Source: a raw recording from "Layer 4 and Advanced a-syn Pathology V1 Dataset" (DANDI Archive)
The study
Alpha-synuclein preformed fibrils, which seed Lewy-like aggregates, were injected into mouse primary visual cortex (V1), and neuronal calcium was imaged there in living mice months later. One arm follows layer 4; this recording is from the other, on advanced pathology in Thy1-jRGECO1a mice.

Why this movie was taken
It is one of many runs collected to follow V1 activity. Mouse 1226 was imaged 12 months after injection; the file does not say whether it received fibrils or was a control. The run is labelled DG, read as drifting gratings; stimulus times are not stored. Left: two-photon fluorescence of jRGECO1a, a red calcium indicator in excitatory neurons, brighter when they fire; it does not label aggregates. Right: the same field as dF/F against each pixel's 30th percentile, black 0%, white +52%; fine speckle is noise and embossed edges are tissue motion. The clip covers 0 to 59.6 s in 150 frames, about 0.4 s apart, each averaging 4 raw frames taken at 10 Hz (raw frames 26-625 of 1500). Frames were rigidly aligned and smoothed in time and space, so brief events are blurred. Bleaching is uncorrected. Spatial scale and imaging depth are not given; the view may be rotated or mirrored.

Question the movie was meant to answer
During a visual stimulation run, which parts of the field change in calcium signal, when, and how strongly?

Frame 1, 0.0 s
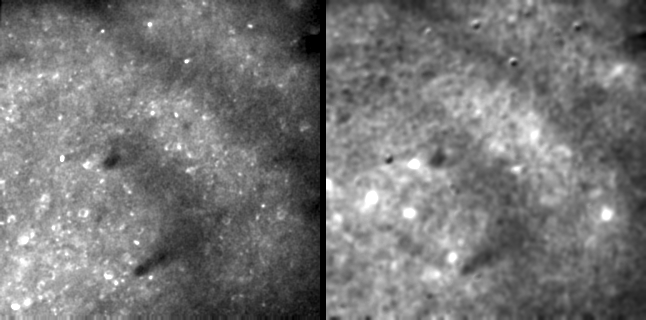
Excitatory neurons of mouse V1 fill this field, and a sparse subset is already active as the clip opens. Each spike opens voltage-gated calcium channels, and calcium binding brightens jRGECO1a, which reports firing with a lag and blurs single spikes together. Somata appear as small discs or rings, the rings because the indicator is largely kept out of the nucleus, while the diffuse glow between them is neuropil, the pooled dendrites and axons. The dark oblique streak and dark patches are probably blood vessels and their shadows, which hold no indicator.

In V1 generally, drifting gratings drive neurons tuned to orientation and direction, so different stimuli should recruit different subsets. The run asks which cells respond and how strongly; fibril-seeded pathology might alter that, but this animal's treatment is unknown and aggregates are unlabelled.

Right now about five compact, soma-sized spots reach the +52% ceiling, most of them on one side of the presumed vessels and one isolated across the field. Neuropil is raised over the whole field, by about 25% on average, and most (about 31%) in a broad band beyond the vessels and in the lower field across them. That suggests widely shared input, though slow drift or bleaching could contribute. Several of the brightest points in the fluorescence show only embossed edges in dF/F, so they are not clearly firing; they may be lysosomal indicator, known for jRGECO1a in mouse V1 (PMC4846379), or age-related lipofuscin.

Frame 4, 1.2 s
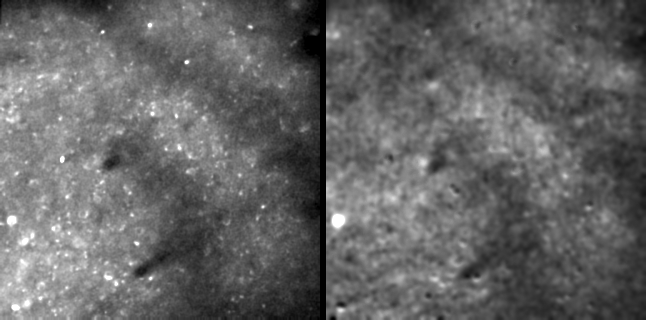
The first group of active neurons falls quiet while a different neuron fires strongly, so activity passes from one sparse subset to another. The cell beside the lower vessel fades first, by 0.4 s, and the others follow over about a second. In Thy1-jRGECO1a lines the indicator's half-decay is only about 0.1-0.2 s (PMC6181368), so this fading, blurred by frame averaging, should follow falling spiking closely. The staggered order argues against a single focus shift, though changing embossed edges show some tissue motion.

Near the vessels, one soma-sized spot peaks around 0.4-0.8 s and is gone by 1.2 s, suggesting a short burst. A ring-shaped soma at the field's edge, already near the ceiling at 0.0 s, climbs past it and stands out ever more clearly, probably through sustained spiking.

Neuropil dims over the same second across the whole field, by 5 points of dF/F or more in every region and most in the band and the lower field. Waning shared input would explain this, and a grating change or a shift in brain state could drive it. Because every region falls, fast bleaching early in the run could also contribute; without stimulus times, we cannot tell.

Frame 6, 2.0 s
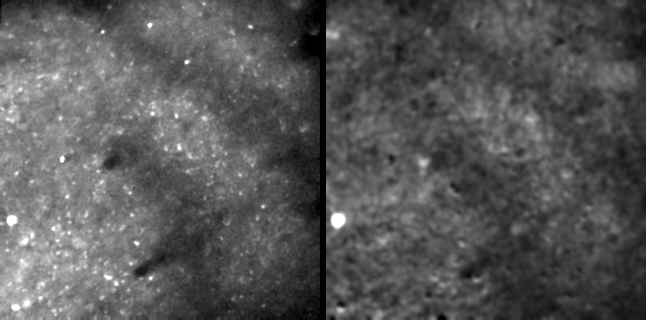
The neuron at the field's edge stays strongly active while the network around it quiets further. Its soma stays above the +52% ceiling through 2.0 s, at least 0.8 s in all, longer than the earlier short burst near the vessels. That favours continued spiking or slow clearance of a large calcium load, but clipping hides whether calcium is still climbing or already falling.

Neuropil fades over much of the field, most clearly on this cell's side of the vessels, while part of the band beyond them stays relatively raised. Uneven fading points to waning pooled input more than a uniform brightness drop, though a small focus shift could contribute.

Beside the upper presumed vessel, a small spot stays moderately raised, slightly weaker by 2.0 s. It outlasts the fading of the dark patch next to it, so it could be a weakly active soma, but vessel-edge motion remains possible. No new neuron reaches the ceiling, so strong firing stays very sparse.

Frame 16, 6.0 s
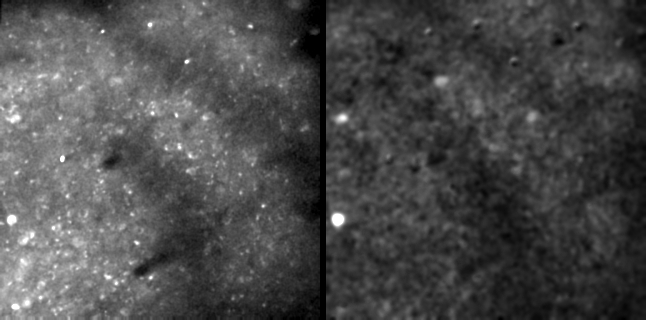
The network moves out of its quiet spell as a few new neurons fire one after another, while the neuron at the field's edge stays strongly active. That cell's fluorescence sags until 3.6 s, when it dips just below the ceiling, then rises again by 4.0 s and stays high to 6.0 s. jRGECO1a clearing after a single burst should only decline, so renewed spiking on top of high calcium is more likely.

A neighbour along the same edge brightens weakly at 2.8 s and fades by 4.0 s. Another, farther along, rises by 4.8 s, dips at 5.2 s and is strong at 6.0 s, suggesting two bursts. By then two more soma-sized spots have appeared in or near the neuropil band, the stronger one also visible as a disc in fluorescence.

The band itself keeps dimming, so these cells are recruited without a visible surge of pooled input; a new grating could do this, but so could spontaneous firing. The spot beside the upper vessel fades, partly recovers at 4.4-4.8 s with a dark partner beside it, and fades again, so either a weakly active soma or motion at the vessel's edge remains possible.

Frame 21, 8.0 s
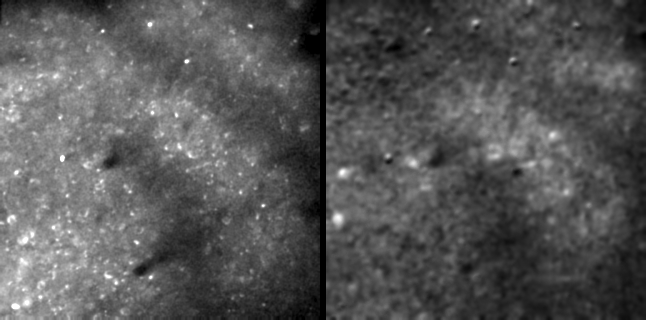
The network shifts from a few isolated neurons to broader local activity beyond the vessels, where neuropil rises from about 6.8 s and is strongest at 8.0 s. This regional rise suggests renewed pooled input; a new grating or a state change could drive it.

Its cells do not act as one. The two band neurons seen at 6.0 s fade at different times, the stronger first, while another soma builds from 6.4 to 7.2 s. By 8.0 s several small spots join the brighter neuropil.

The long-active edge neuron finally declines, leaving the ceiling over most of its soma by 7.6 s and showing a ring in fluorescence, probably as spiking slows and calcium is cleared. Its neighbour fades from 6.4 s, while another spot between that neighbour and the long-active cell brightens.

Tissue motion also increases: embossing strengthens, and ring-shaped somata beside the upper vessel look sharper. A small focus shift may therefore explain the spots there and exaggerate the edge cell's fall. The thin oblique line could be a neurite or a displaced vessel edge.

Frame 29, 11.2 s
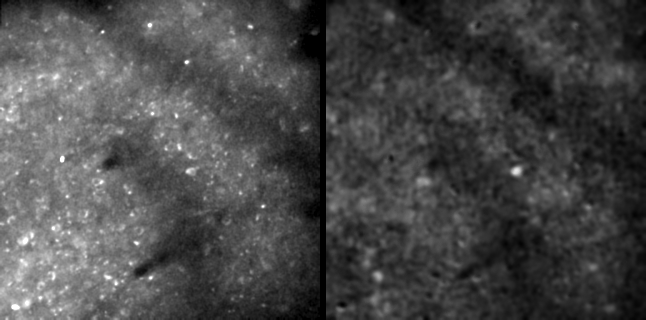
The network's broad activation beyond the vessels peaks near 8.4 s, a second rise follows in the upper field at 10.0-10.4 s, and both subside, leaving one strongly firing neuron by 10.8 s. At the first peak, band neuropil is brightest and two band somata reach the ceiling. The one on the far side fades by 9.2 s, while the one nearer the vessels stays strong until about 9.6 s, so cells sharing this pooled input still differ in spiking or calcium clearance.

As the band dims, upper-field neuropil climbs to about +18%, so pooled input moves between territories rather than simply waning. Two neurons rise with it. A band soma nears the ceiling at 10.4 s and is nearly gone by 11.2 s. A neuron at the band's vessel-side margin, no brighter than baseline at 8.0 s, clips at 10.4-10.8 s, appears in fluorescence, and then dims slightly. Their separate time courses favour bursts over refocusing. The long-active edge neuron nears baseline by 10.8 s.

The spot beside the upper vessel holds near +40% from 8.0 to 9.6 s while the tissue's small displacement reverses, so a firing soma is now likelier than motion. Late darkening along the oblique vascular shadow could reflect delayed vessel dilation absorbing light, though a focus shift could also explain it.

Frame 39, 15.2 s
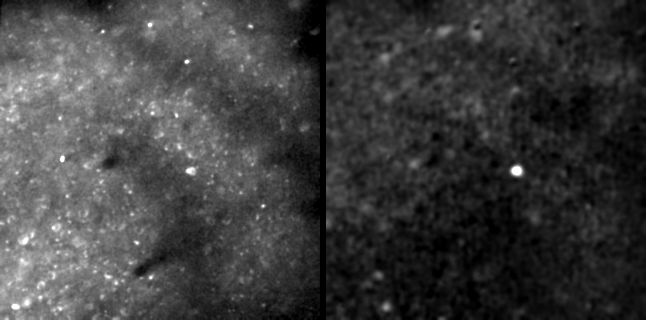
The neuron at the band's vessel-side margin falls quiet, then fires a second, stronger burst. It is near baseline by 12.0 s and stays low through 13.2 s, returns at 14.0 s and clips from 14.4 to 15.2 s, when its fluorescence roughly doubles. Recovery at the same place while nearby somata stay in view favours renewed spiking over refocusing. Its two bursts are about 4 s apart; a repeated preferred grating or spontaneous bursting could explain this.

During its silence, a nearby band soma brightens at 12.0-12.4 s, and neuropil rises modestly in the band and the lower field, peaking at 12.8 s. The two cells therefore alternate rather than share one drive.

At 14.4-14.8 s neuropil rises across the upper field beyond the band, with several small spots, and partly subsides by 15.2 s. The lower field does not follow, which argues for regional pooled input over a global brightness change, and the tissue barely moves while the wave comes and goes. It arrives about 4 s after the upper-field rise at 10.4 s, with the lower and band rise between them. The clipped neuron outlasts this wave, probably through continued spiking.

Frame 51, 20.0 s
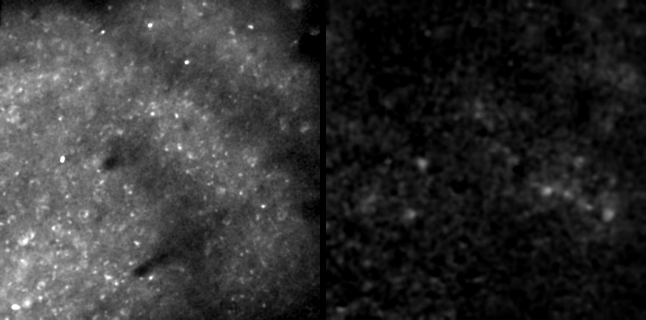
The network drops back from one dominant cell to brief, scattered firing, then briefly brightens as a whole. The margin neuron falls from the +52% ceiling to near baseline between 15.2 and 16.0 s, as expected if its burst simply ended, given how fast jRGECO1a decays in these mice.

Neuropil in the upper field dims as a central patch, including part of the band, rises moderately at 16.0-16.4 s and then fades. With pooled signal low at 17.6 s, the edge neuron that dominated the first seconds clips again, appears as a disc in fluorescence, and falls back by 19.2 s: a short burst without regional recruitment.

Diffuse signal then returns over most of the field, reaching about +10% at 18.8 s, before dropping by 19.6 s. The upper field leads at 18.4 s, keeping the 4 s spacing of its rises at 10.4 and 14.4 s. The margin neuron joins only weakly, so pooled input recurs more reliably than this cell's strong firing. Afterwards a row of weak spots remains across the band's far side, probably a small local group.

The spot beside the upper vessel reaches about +45% at 18.8 s and fades by 19.6 s, while a close neighbour peaks at 19.2 s and lingers. Separate time courses favour two active somata, though the tissue also shifts as they appear.

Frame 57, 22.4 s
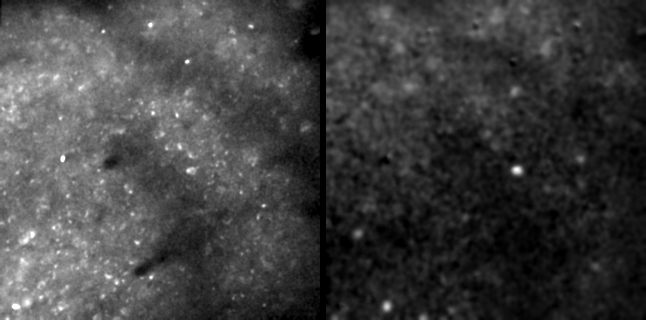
The network hands activity from a small local group to one strong neuron and a broad upper-field wave. The row across the band's far side strengthens at 20.4-20.8 s, with its far-end soma brightest, then fades over the next 1-1.5 s. Its members peak and decline at different times, and a small cluster elsewhere in the band rises and falls alongside, so they probably share some input but spike separately.

As this group quiets, a soma at the band's vessel-side margin rises at 22.0 s and clips at 22.4 s, appearing as a disc in fluorescence. It is the margin neuron that burst earlier, firing at the same site. Upper-field neuropil rises with it while much of the lower field stays dim, as it did at 10.4, 14.4 and 18.4 s, so this is the fourth upper-field rise at an even spacing of about 4 s. Such regular timing suggests a repeating stimulus more than drifting arousal, although stimulus times are missing. Dark pits at bright points show a small tissue shift at the same moment, which may inflate this wave. Across the vessels, two or three isolated spots also brighten, outside the wave.

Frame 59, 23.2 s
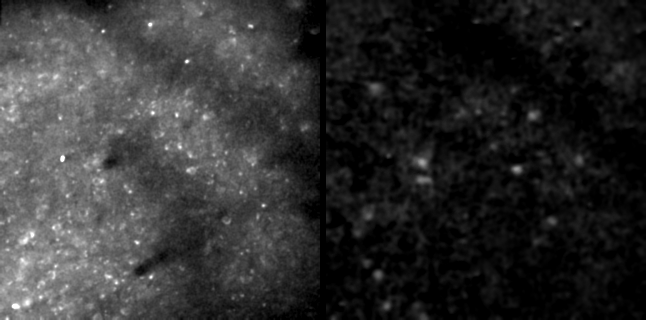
The upper-field wave collapses, leaving scattered cells active. Neuropil dims modestly by 22.8 s, then falls near baseline by 23.2 s. In Thy1-jRGECO1a mice the indicator halves in 0.1-0.2 s (PMC6181368), so waning pooled input alone can account for a fall this quick. The tissue is still displaced as the signal disappears, which argues that motion did not create the wave, though it may have sharpened edges within it. The margin neuron stays bright but shrinks and dims, outlasting the diffuse signal as it did after 14.4 s, probably through later spiking.

Two neighbouring upper-field spots separate in time: one fades while the other peaks near 22.8 s and persists, which a uniform focus shift would not readily produce. Across the vessels, the strongest spot weakens only after 22.8 s, as another appears nearby.

Beside the upper vessel, a pair of spots with a dark gap emerges, and a ring-shaped soma near the lower vessel becomes clearer. Refocusing could explain both, so firing there is uncertain.

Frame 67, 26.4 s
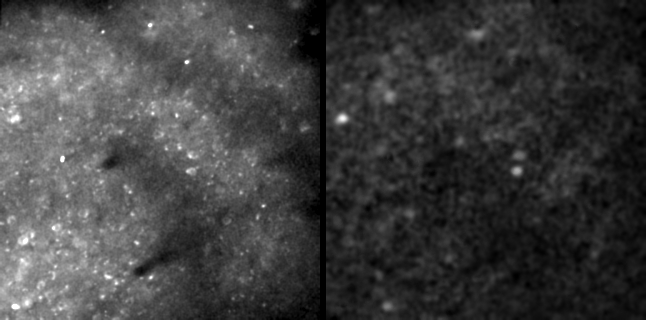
Activity passes between individual neurons, then broadens into another modest upper-field neuropil rise. The margin neuron falls quiet by 23.6 s. At 24.4 s, a soma between the vessels and the field's edge, one of those active at the very start, nears the ceiling and appears as a bright ring in fluorescence. It fades over more than 2 s without a second peak; jRGECO1a clears much faster than that, so its spiking probably tapers off rather than stopping at once.

An edge neuron across the vessels from the band brightens at 24.4 s, is near baseline by 25.2 s, returns at 26.0 s and nearly reaches the ceiling at 26.4 s, suggesting two bursts. The long-active edge neuron of the opening, lower in the field, fires again at 25.2-26.0 s and falls back by 26.4 s, so the edge cells do not fire together.

The margin neuron reappears at 26.0 s with a close neighbour as upper-field neuropil rises, once more about 4 s after the previous wave. Dark pits are less evident and the tissue hardly moves, which favours real shared input, most simply from a repeating stimulus. Of the pair beside the upper vessel, one spot lingers past 24.4 s at nearly full strength while the tissue's displacement reverses, so firing is likely there; the weaker one fades first and stays uncertain.

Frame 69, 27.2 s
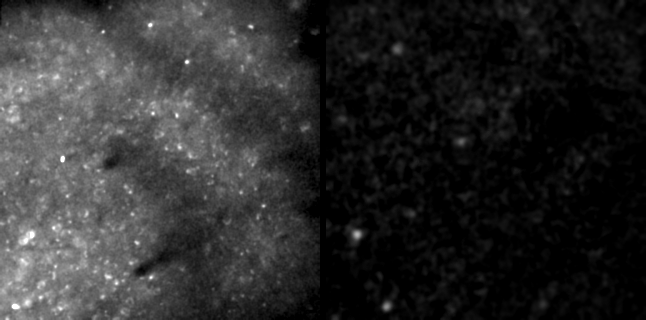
The network swaps its active cells as pooled signal collapses across the whole field. Diffuse dF/F eases at 26.8 s and drops steeply by 27.2 s, this time in the lower field too. The edge neuron, still strong at 26.8 s, falls almost to baseline in the next 0.4 s; the margin neuron's neighbour fades first, then the margin neuron itself. In Thy1-jRGECO1a mice the indicator halves in 0.1-0.2 s (PMC6181368), so waning input and the end of spiking can explain even so steep a fall, and the tissue shows almost no sideways shift as it happens.

Against this dimming, a soma in the lower field, across the vessels from the band, rises from a faint signal at 26.8 s and also brightens in fluorescence, suggesting a new burst. Another near the lower edge strengthens modestly, and an upper-field spot emerges. Uniform signal loss cannot explain these gains. The spot beside the upper vessel peaks at 26.8 s and persists with slight embossing, so its source remains uncertain.

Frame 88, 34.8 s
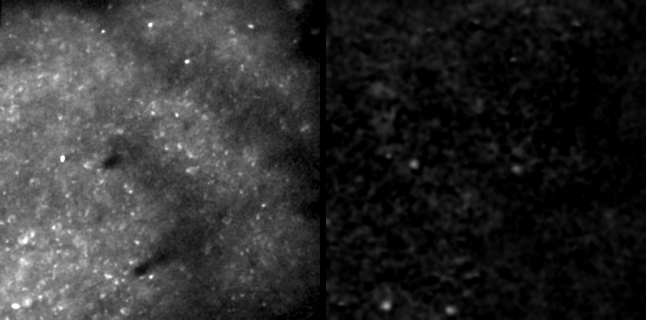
Activity becomes sparse and intermittent: small groups of neurons brighten in turn, separated by near-silence. The lower-field cell that was rising at 27.2 s clips at 27.6-28.0 s and weakens by 28.4 s, a burst of about a second. Meanwhile neuropil rises in the band and in a patch of the lower field across the vessels, so pooled input is no longer confined to the upper field. A soma at the band's vessel-side margin, near but distinct from the margin neuron, brightens most. By 29.6 s almost everything is near baseline.

The strongest pooled rise of this stretch comes at 30.4-30.8 s in the upper and lower fields, about 4 s after the wave at 26.4 s; a weaker upper-field rise follows at 34.4-34.8 s. With each, the soma beside the upper vessel, at the site of an earlier ambiguous spot, and the margin neuron rise together, near 31 s and again at 34.4 s, more weakly. Between them a different set is active at 32.0 s. A shared preferred grating would explain this pairing and its 4 s return. Fine embossing accompanies both appearances, but the vessel-side spot has now returned under opposite tissue displacements, which favours a firing soma over refocusing.

A soma near the lower edge rises from 33.6 s, peaks at 34.4 s within the weaker wave, and already dims by 34.8 s.

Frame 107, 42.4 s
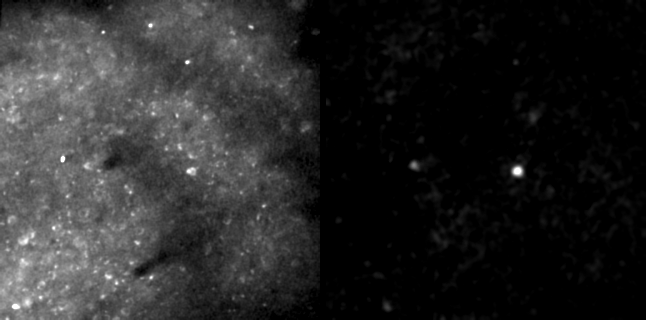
The network repeats itself: two sets of neurons take turns, and each returns after roughly 4 s. After near-silence at 36.0 s, a soma just above the upper vessel clips at 36.8-37.2 s and brightens in fluorescence, joined by a lower-edge soma and by the edge neuron that dominated the opening. All three return at 40.8-41.6 s, with the vessel cell weaker and the edge neuron stronger. The background is modestly raised the first time and nearly dark the second, so one shared brightness change is a poor explanation.

The margin neuron and a lower-field soma, both active at 34.4-34.8 s, return weakly at 38.4 s with a small upper-field neuropil rise. At 42.4 s the margin neuron clips, while its partner beside the upper vessel returns moderately. With little embossing now, this favours firing and weakens the earlier refocusing alternative.

The margin neuron has thus peaked about every 4 s since 10.8 s, with strong and weak returns, and the edge neuron's later bursts fall on multiples of 4 s. A regularly cycling grating sequence fits best, with amplitude set by each cell's tuning; a spontaneous rhythm is less likely, since a run without gratings in another mouse of this dataset shows no 4 s rhythm.

Between these returns, two neighbouring band somata fire at 40.0 s and are quiet by 41.2 s.

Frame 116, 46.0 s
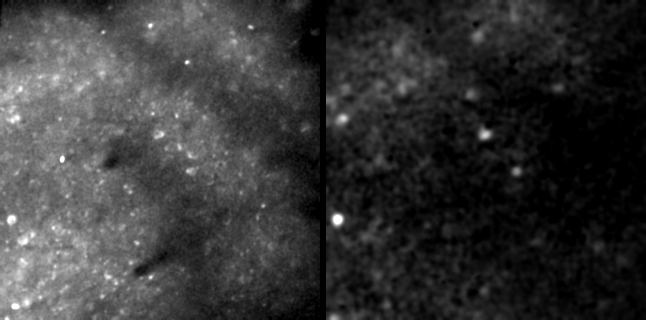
The network falls nearly silent, then recruits a different mix of neurons on a rising upper-field neuropil background. The margin neuron and its partner beside the upper vessel fade by 43.6 s; weak spots return at 44.0 s. By 44.8 s neuropil, an upper edge soma and the margin neuron are rising.

The long-active edge neuron of the opening, lower on the same edge and faint at 44.8 s, clips by 45.6 s and stands out as a disc in fluorescence, favouring a strong burst. At 46.0 s a band soma strengthens as the margin neuron weakens, so shared input does not synchronise them. The upper edge soma dips and recovers, suggesting renewed spiking.

The margin neuron returns after only about 3 s, with its partner barely visible at 44.0-44.8 s, so single cells do not keep strict time. The edge neuron, however, fires 4 s after its burst at 41.6 s, and upper-field neuropil peaks near 46 s, about 4 s after a slight rise at 42 s, so the population rhythm persists. The margin neuron also clipped at 42.4 s almost without neuropil, so that pairing is not obligatory. A cycling stimulus remains the simplest drive; dark pits show small shifts that may add to this wave.

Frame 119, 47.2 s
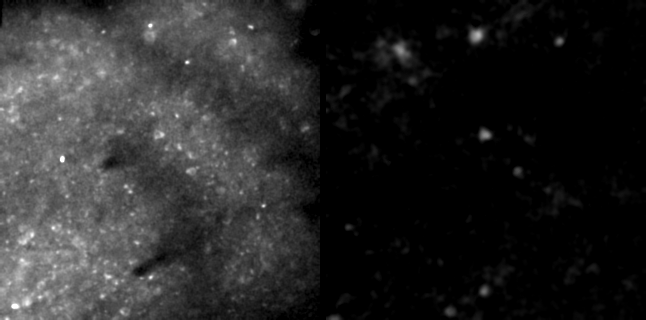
The upper-field wave collapses while firing passes to a few new neurons. Neuropil fades first in the lower field, and a remnant in the upper field lasts until 46.8 s before nearly vanishing. Waning pooled input with calcium clearance would explain this, though a focus shift may deepen it.

The lower edge soma drops from the ceiling to about +32% within 0.4 s and is gone by 46.8 s, as expected when a burst ends. A close neighbour outlasts it, and cells elsewhere hold position, so sideways motion alone is a poor explanation. The upper edge soma fades later.

Meanwhile, an upper-field soma climbs from faint to clipping by 46.8 s, becoming a distinct disc in fluorescence, and barely dims by 47.2 s. Another strengthens within a diffuse halo, perhaps its own dendrites or local neuropil. Two weaker somata emerge near the lower vessel and lower edge. These gains against falling background favour separate firing over shared brightness changes. The strong band soma declines more gradually, from about +38% to +22% over 0.8 s, probably through continued spiking.

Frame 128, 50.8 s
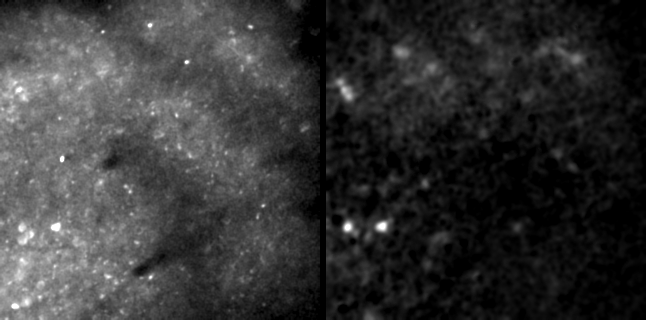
Firing passes from a cluster in the neuropil band to two neurons across the vessels, with near-silence between. The band soma that was already moderately active and the margin neuron both clip by 47.6 s and hold through 48.0 s; a close neighbour of the margin neuron and a weaker fourth cell join them. Bright somata in fluorescence and little neuropil rise around them favour bursts over a shared brightness change. The margin neuron dims first, at 48.4-48.8 s, while the band soma is still clipped at 48.4 s, and all four are near baseline by 49.6 s. The group probably shares a trigger but differs in how long each cell spikes.

As the cluster fades, a field-edge soma across the vessels brightens and persists through the quiet; a neighbour adjoins it by 50.8 s. Lower in the field, two somata appear at 50.4 s and clip by 50.8 s, standing out as discs in fluorescence. Upper-field neuropil rises at the same time, again about 4 s after its last wave, but this pair lies outside its strongest part, so local pooled input there need not be large for strong firing. A grating change would explain the switch, though spontaneous activity could contribute.

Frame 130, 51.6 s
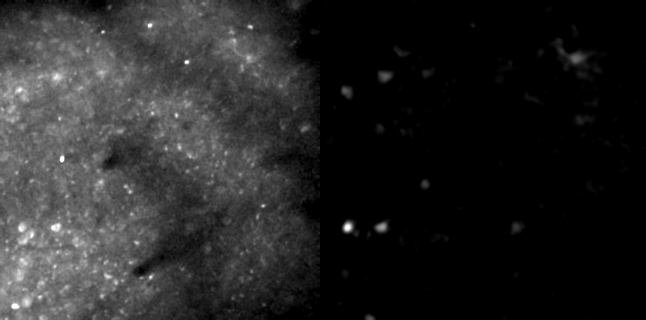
The network falls back to near-silence while a few neurons hold elevated calcium. Neuropil drops steeply by 51.2 s and is almost gone across the field by 51.6 s, probably as pooled input wanes and calcium clears. A focus shift may deepen so widespread a fall, and signals below baseline simply read as black.

The two lower-field somata that clipped together now diverge: one stays near the ceiling while the other dims over 0.8 s. Their onset may have shared a trigger, but spiking or calcium clearance then differed. The field-edge pair also fades unevenly, leaving one spot. Between it and the upper-field spots, a soma faint at 51.2 s strengthens and brightens in fluorescence by 51.6 s, suggesting new firing against the falling background.

On the band's far side, an upper-field soma keeps a branched signal that partly follows a thin process in fluorescence. This favours calcium in its own dendrites over diffuse neuropil, though motion could contribute.

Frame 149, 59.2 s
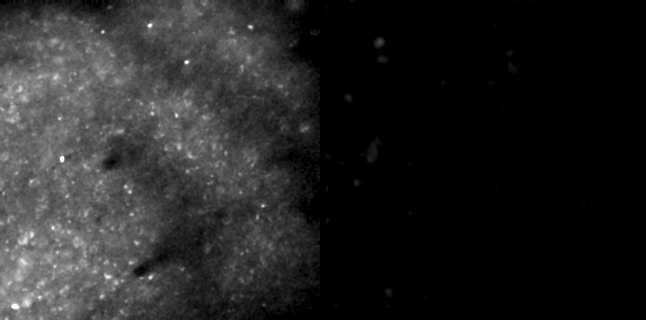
The network alternates between near-silence and brief regional waves, and a few somata fire in turn before it ends nearly quiet. At 52.4-52.8 s a soma at the band's vessel-side margin fires strongly as diffuse signal rises across the field beside the oblique vascular shadow; both are gone by 54.0 s. Pooled input is plausible, but because the rise follows the shadow, tissue motion or altered blood absorption could contribute.

The branched upper-field soma is silent by 53.2 s and strong again at 54.4-54.8 s, with a faint upper-field rise, suggesting renewed spiking. Another soma on the band's far side fires then without much neuropil, appearing in fluorescence. At 56.0-56.4 s a different wave fills the lower and central field, about 4 s after the last one there, brightest at a spot below the upper vessel that reaches the ceiling; by 56.8 s it is already fading. An upper-field soma near the opposite edge, active at 52.4-52.8 s, also returns after about 4 s. The upper field rises faintly once more at 58.4 s, so the two territories still take turns, each on a 4 s cycle.

By 59.2 s only weak spots remain. Waning input fits, but bleaching or focus drift may deepen the quiet. The even timing points to a cycling stimulus, but without stimulus times no single response can be assigned to a grating.

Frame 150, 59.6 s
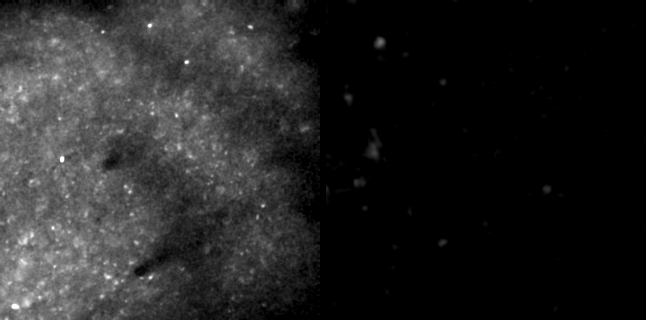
The network ends in sparse firing, with a few neurons across the vessels from the band gaining calcium while pooled input stays quiet. Three weak signals seen at 59.2 s strengthen there, and a soma nearer the field's edge also brightens in fluorescence. One is irregular with a short extension, possibly a soma and proximal dendrite, although motion could shape it. Two compact spots newly emerge, one in the band and one near the lower vessel. All remain well below the +52% ceiling, so these are probably modest or early responses, and the clip ends before they can be followed.

Other spots fade, including a neighbour of the strongest signal. A pair flanking a constant bright point was probably displacement. The thin oblique process also becomes fainter, so slight refocusing may contribute, but gains and losses side by side favour separate firing over uniform dimming.

